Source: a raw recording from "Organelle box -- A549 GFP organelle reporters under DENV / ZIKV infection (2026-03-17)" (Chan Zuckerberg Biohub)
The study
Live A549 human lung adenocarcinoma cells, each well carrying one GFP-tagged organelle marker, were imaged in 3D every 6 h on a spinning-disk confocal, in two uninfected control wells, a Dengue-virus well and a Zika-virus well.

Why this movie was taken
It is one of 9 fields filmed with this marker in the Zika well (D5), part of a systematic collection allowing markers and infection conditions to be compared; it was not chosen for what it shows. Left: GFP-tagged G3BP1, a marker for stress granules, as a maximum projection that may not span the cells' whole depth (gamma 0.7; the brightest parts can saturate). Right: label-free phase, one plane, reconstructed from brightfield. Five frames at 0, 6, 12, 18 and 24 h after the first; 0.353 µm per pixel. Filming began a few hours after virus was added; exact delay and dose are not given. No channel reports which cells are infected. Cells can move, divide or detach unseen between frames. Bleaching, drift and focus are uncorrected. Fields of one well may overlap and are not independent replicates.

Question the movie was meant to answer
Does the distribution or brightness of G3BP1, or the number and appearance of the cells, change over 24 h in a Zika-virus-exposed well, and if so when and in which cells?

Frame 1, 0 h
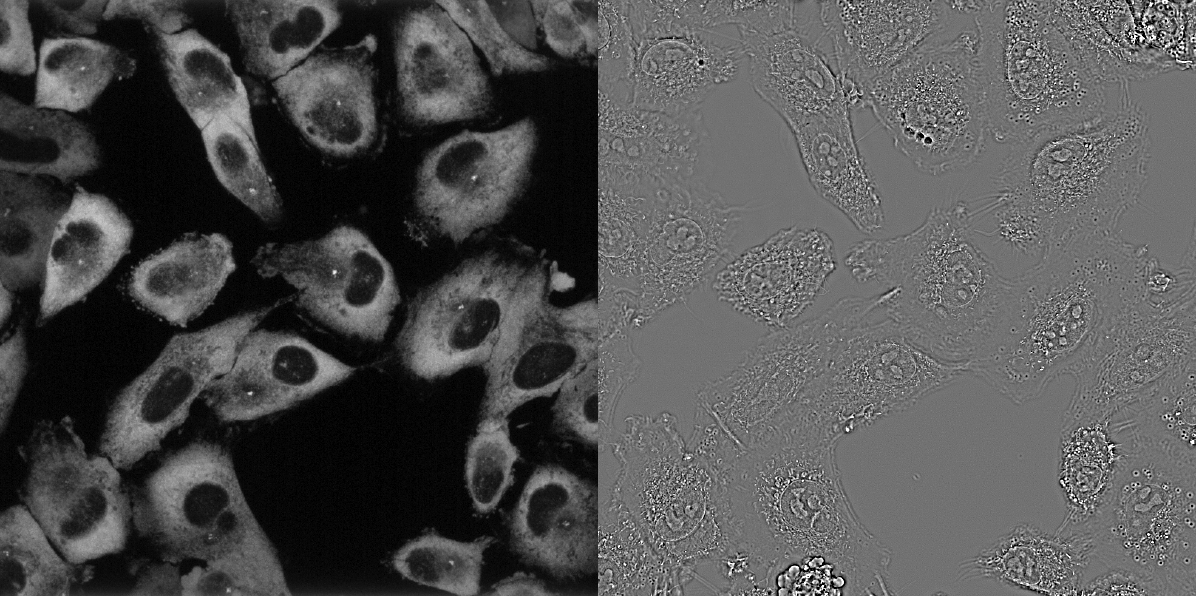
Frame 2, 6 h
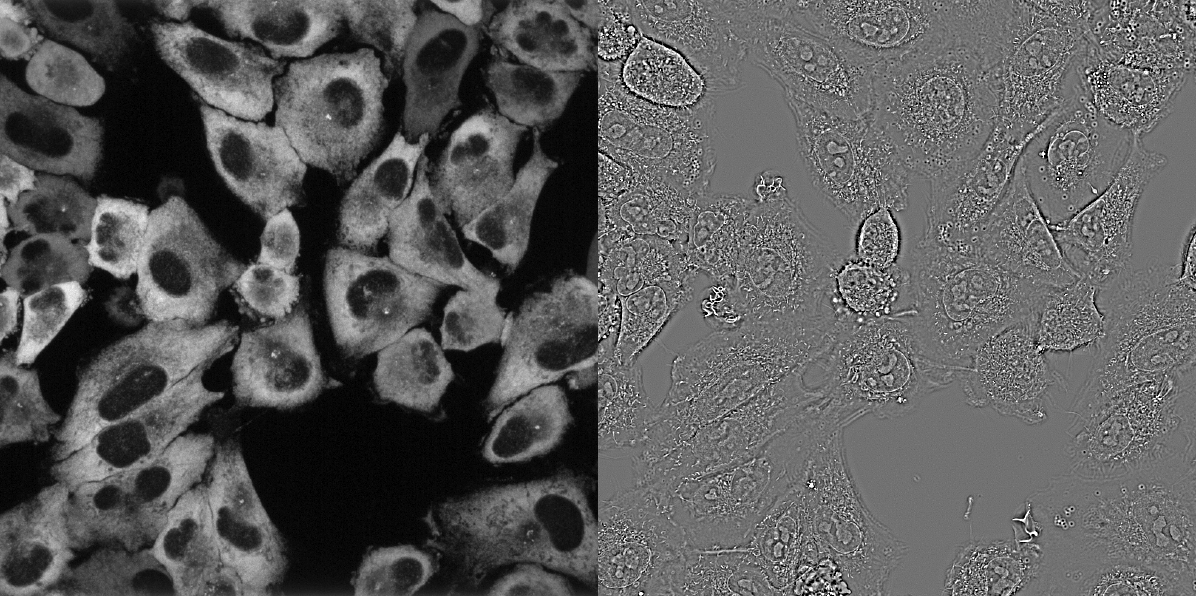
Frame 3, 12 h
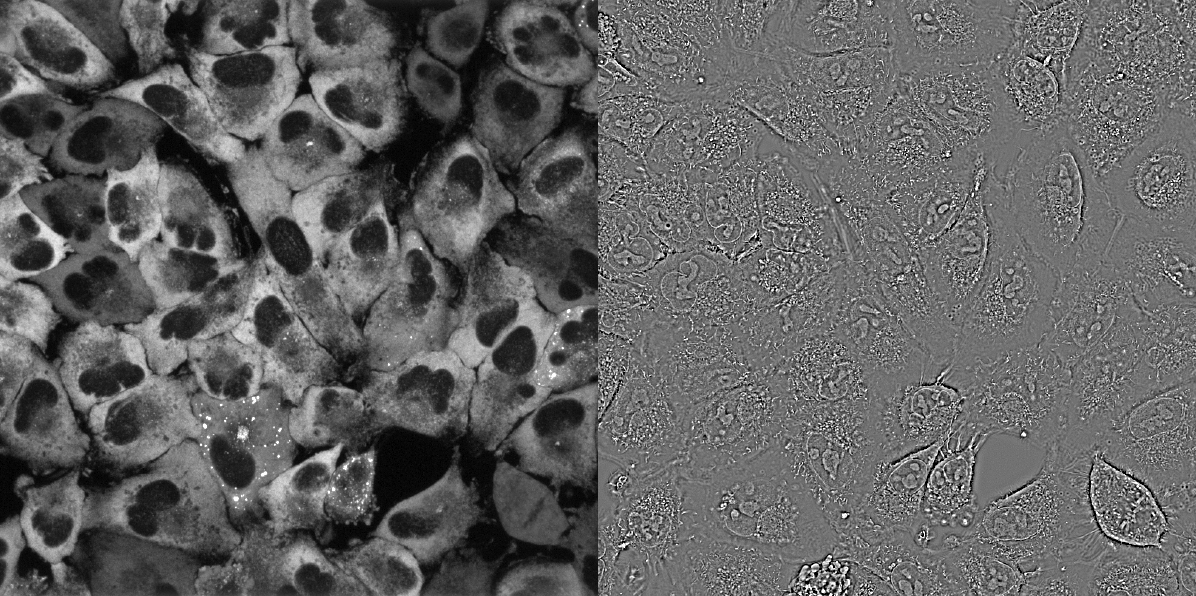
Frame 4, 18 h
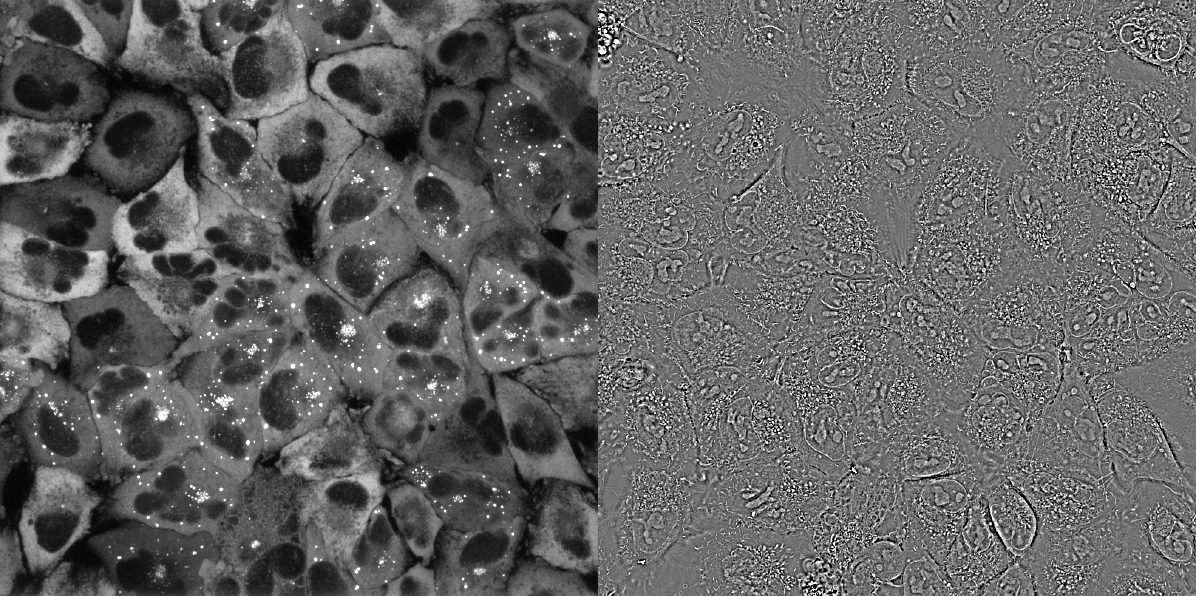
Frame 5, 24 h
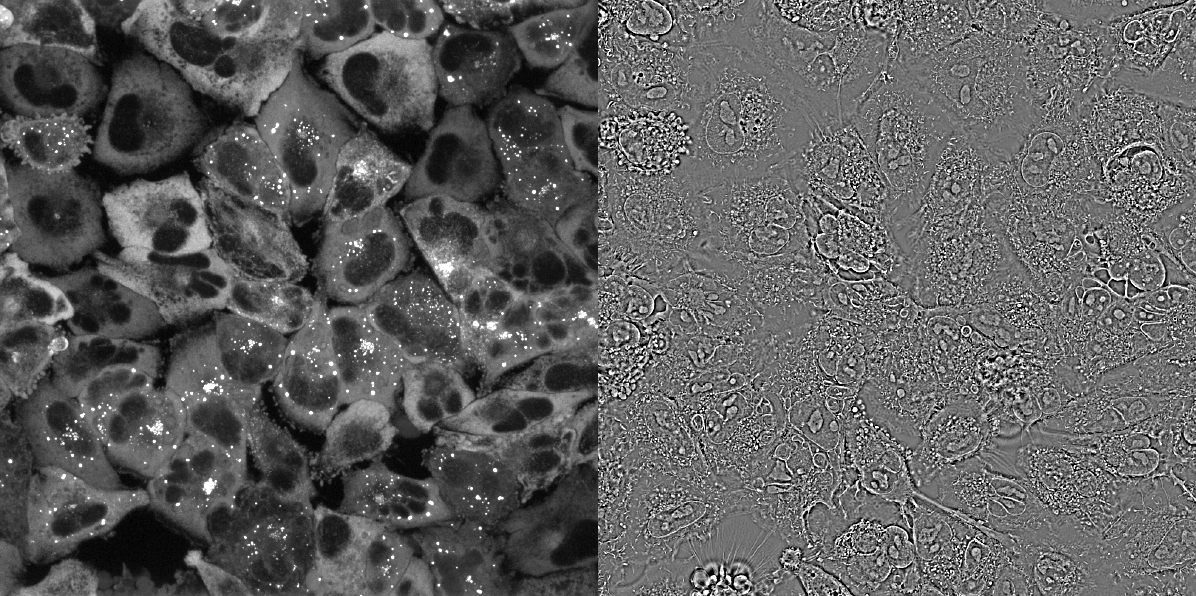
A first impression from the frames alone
Dissolved G3BP1 looks smooth and featureless in granule-bearing cells, and the mottled juxtanuclear zone seems to be lost. Seen: granule-free cells have a mottled cytoplasm, often with a textured, G3BP1-poor area in the bay of the nucleus. In granule-bearing cells at 18 and 24 h, and in the spread responder at 12 h, the G3BP1 outside condensates is even almost to the cell edge, and a tight condensate cluster sits beside the nucleus. The notes describe the condensates but not this change in the dissolved pool. Inference: G3BP1 may be leaving polysomes or the ER surface, organelles may be redistributing, or the cells may be flatter. If real, texture would give a second readout of the switch, independent of counting granules, and might precede it.

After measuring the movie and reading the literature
Protein background is more even in granule-bearing cells
In two Zika-exposed fields from one well, cells that carry stress granules mostly show a more even spread of the remaining G3BP1 than granule-free neighbours, but whether each cell changes as its granules form, and whether this is more than a change in cell thickness, is untested.

Missing or adverse tests first. No channel shows thickness, ribosomes, ER or infection, so cause is untested. The one cell that could be followed kept its coarse unevenness when granules appeared (0.43, 0.44, 0.42 at 12, 18, 24 h), so loss of the G3BP1-poor juxtanuclear zone within a cell is not shown. Fine texture was mixed in tile and disc analyses, and a count of dark holes showed no difference.

Stress granules form when translation initiation stalls and G3BP1 condenses with released mRNA (established knowledge). The first reader saw that the remaining dissolved G3BP1 looks smoother in granule-bearing cells. By eye this holds at 12, 18 and 24 h, while uninfected cells look mottled.

I outlined cells, masked granules and measured the rest. In the main field at 18 h, 15 granule-bearing cells had lower coarse unevenness than 15 granule-free ones (0.31 vs 0.48, p 0.0003); 14 of 15 lay below the granule-free median. Fine texture differed less (0.077 vs 0.097, p 0.047; 11 of 15). A second field of the same Zika well repeated both (11 vs 12 cells). Four Dengue cells agreed on the coarse measure only. Sixteen uninfected cells resembled granule-free cells. Brightness matching (23 vs 14 cells) and a sham hole in granule-free cells left the coarse difference. So the association is real in these projections, at the level of cells in two Zika fields, not of independent wells.

On timing, the followed cell's fine texture fell (0.083, 0.084, 0.053) as 19 granules appeared while its neighbour changed little. That is one cell. It was still textured at its last granule-free frame, so smoothing leading granules is not supported.

Could the projection have produced it? Yes. A maximum projection through thicker cytoplasm would fill gaps and cover the juxtanuclear zone, and the nucleus-to-cytoplasm ratio is raised in granule-bearing cells (0.30 vs 0.19 in main). Against this, the ratio does not predict evenness within the granule-bearing group, and the 12 h responder is even with a dark nucleus. Release of G3BP1 from polysome- or ER-linked structure remains a guess, only slightly ahead; virus-driven ER gathering is a third option (abstracts).

No source paper exists. The nearest opened paper shows polysome collapse and granule formation fluidising cytoplasm (PMC10312499); what may be new is only the per-cell association with evenness of remaining G3BP1. Single optical sections with a free fluorescent protein would decide between release and shape.

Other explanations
1. Cell thickness/maximum projection (about 38%), not excluded: a thicker cytoplasm fills holes and covers the juxtanuclear zone. For: nucleus/cytoplasm ratio is 0.30 vs 0.19 in main (p 0.0003), 0.29 vs 0.22 in ZIKV_6 (p 0.10); two of three mitotic cells are as smooth or smoother (0.066, 0.050; third 0.088). This is thicker, not the 'flatter' the first reader proposed. Against: among granule-bearing cells the ratio does not predict coarse evenness (Spearman -0.27, p 0.19) or fine texture (0.03, p 0.90); the 10 with ratio <0.27 are still even (0.073; 0.36) and the 9 granule-free cells with ratio >0.22 less so (0.104; 0.41, a small coarse gap); DENV ratio not raised (0.20 vs 0.18). The ratio is only a proxy for thickness.
2. Virus-driven ER or organelle rearrangement (about 10%): published for flaviviruses (abstracts); phase image not decisive.
3. Noise, brightness, masking or outlining bias (about 7%): brightness matching and sham mask argue against it for the coarse measure; less so for the fine one.

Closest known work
Nearest opened: PMC10312499 (passages): polysome collapse and mRNA condensation into granules make yeast and mammalian cytoplasm more fluid. Same: a cytoplasm-wide change accompanies granules. Different: tracer mobility, no virus, no G3BP1 evenness. PMC6613768 (opened, passages): Zika in fixed Huh7 cells; G3BP1 diffuse in mock cells, colocalised with dsRNA in infected ones; dissolved-pool texture not measured in passages seen. PMC10830107 (opened, passages): Zika RNA prone to G3BP1 condensation. PMC10653888 (opened): PKR-dependent eIF2alpha phosphorylation peaks at 24 h. PMC10754076, PMC7708840, PMC5531678, PMC11637433, PMC9138870, PMC4117795: abstracts only, not opened. Left as possibly new: the per-cell association between granules and evenness of the remaining G3BP1 in virus-exposed live cells; full texts were mostly not read.

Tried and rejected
First tile analysis discarded: condensate detector too permissive. Second tile analysis, granule-bearing vs free, fine: smoother in main at 18 h (0.069 vs 0.091), ZIKV_6 at 12 and 24 h (0.062 vs 0.093; 0.074 vs 0.099) and ZIKV_1 at 12 h (0.069 vs 0.082); no difference in main at 12 h (0.085 vs 0.083) and 24 h (0.093 vs 0.094), DENV_6 at 12 and 18 h (0.083 vs 0.085; 0.086 vs 0.082); opposite in ZIKV_6 at 18 h (0.087 vs 0.083) and ZIKV_1 at 18 and 24 h (0.098 vs 0.089; 0.093 vs 0.074). Tiles straddle cell borders and take granules from neighbours, which may explain this but was not proved. Hand-placed discs: fine p 0.23, coarse p 0.009; many hit edges. 'Holes' measure: no difference. Condensate number does not predict coarse evenness among granule cells (Spearman -0.14, p 0.51). Checks crashed (31 after its main table) and were rerun.

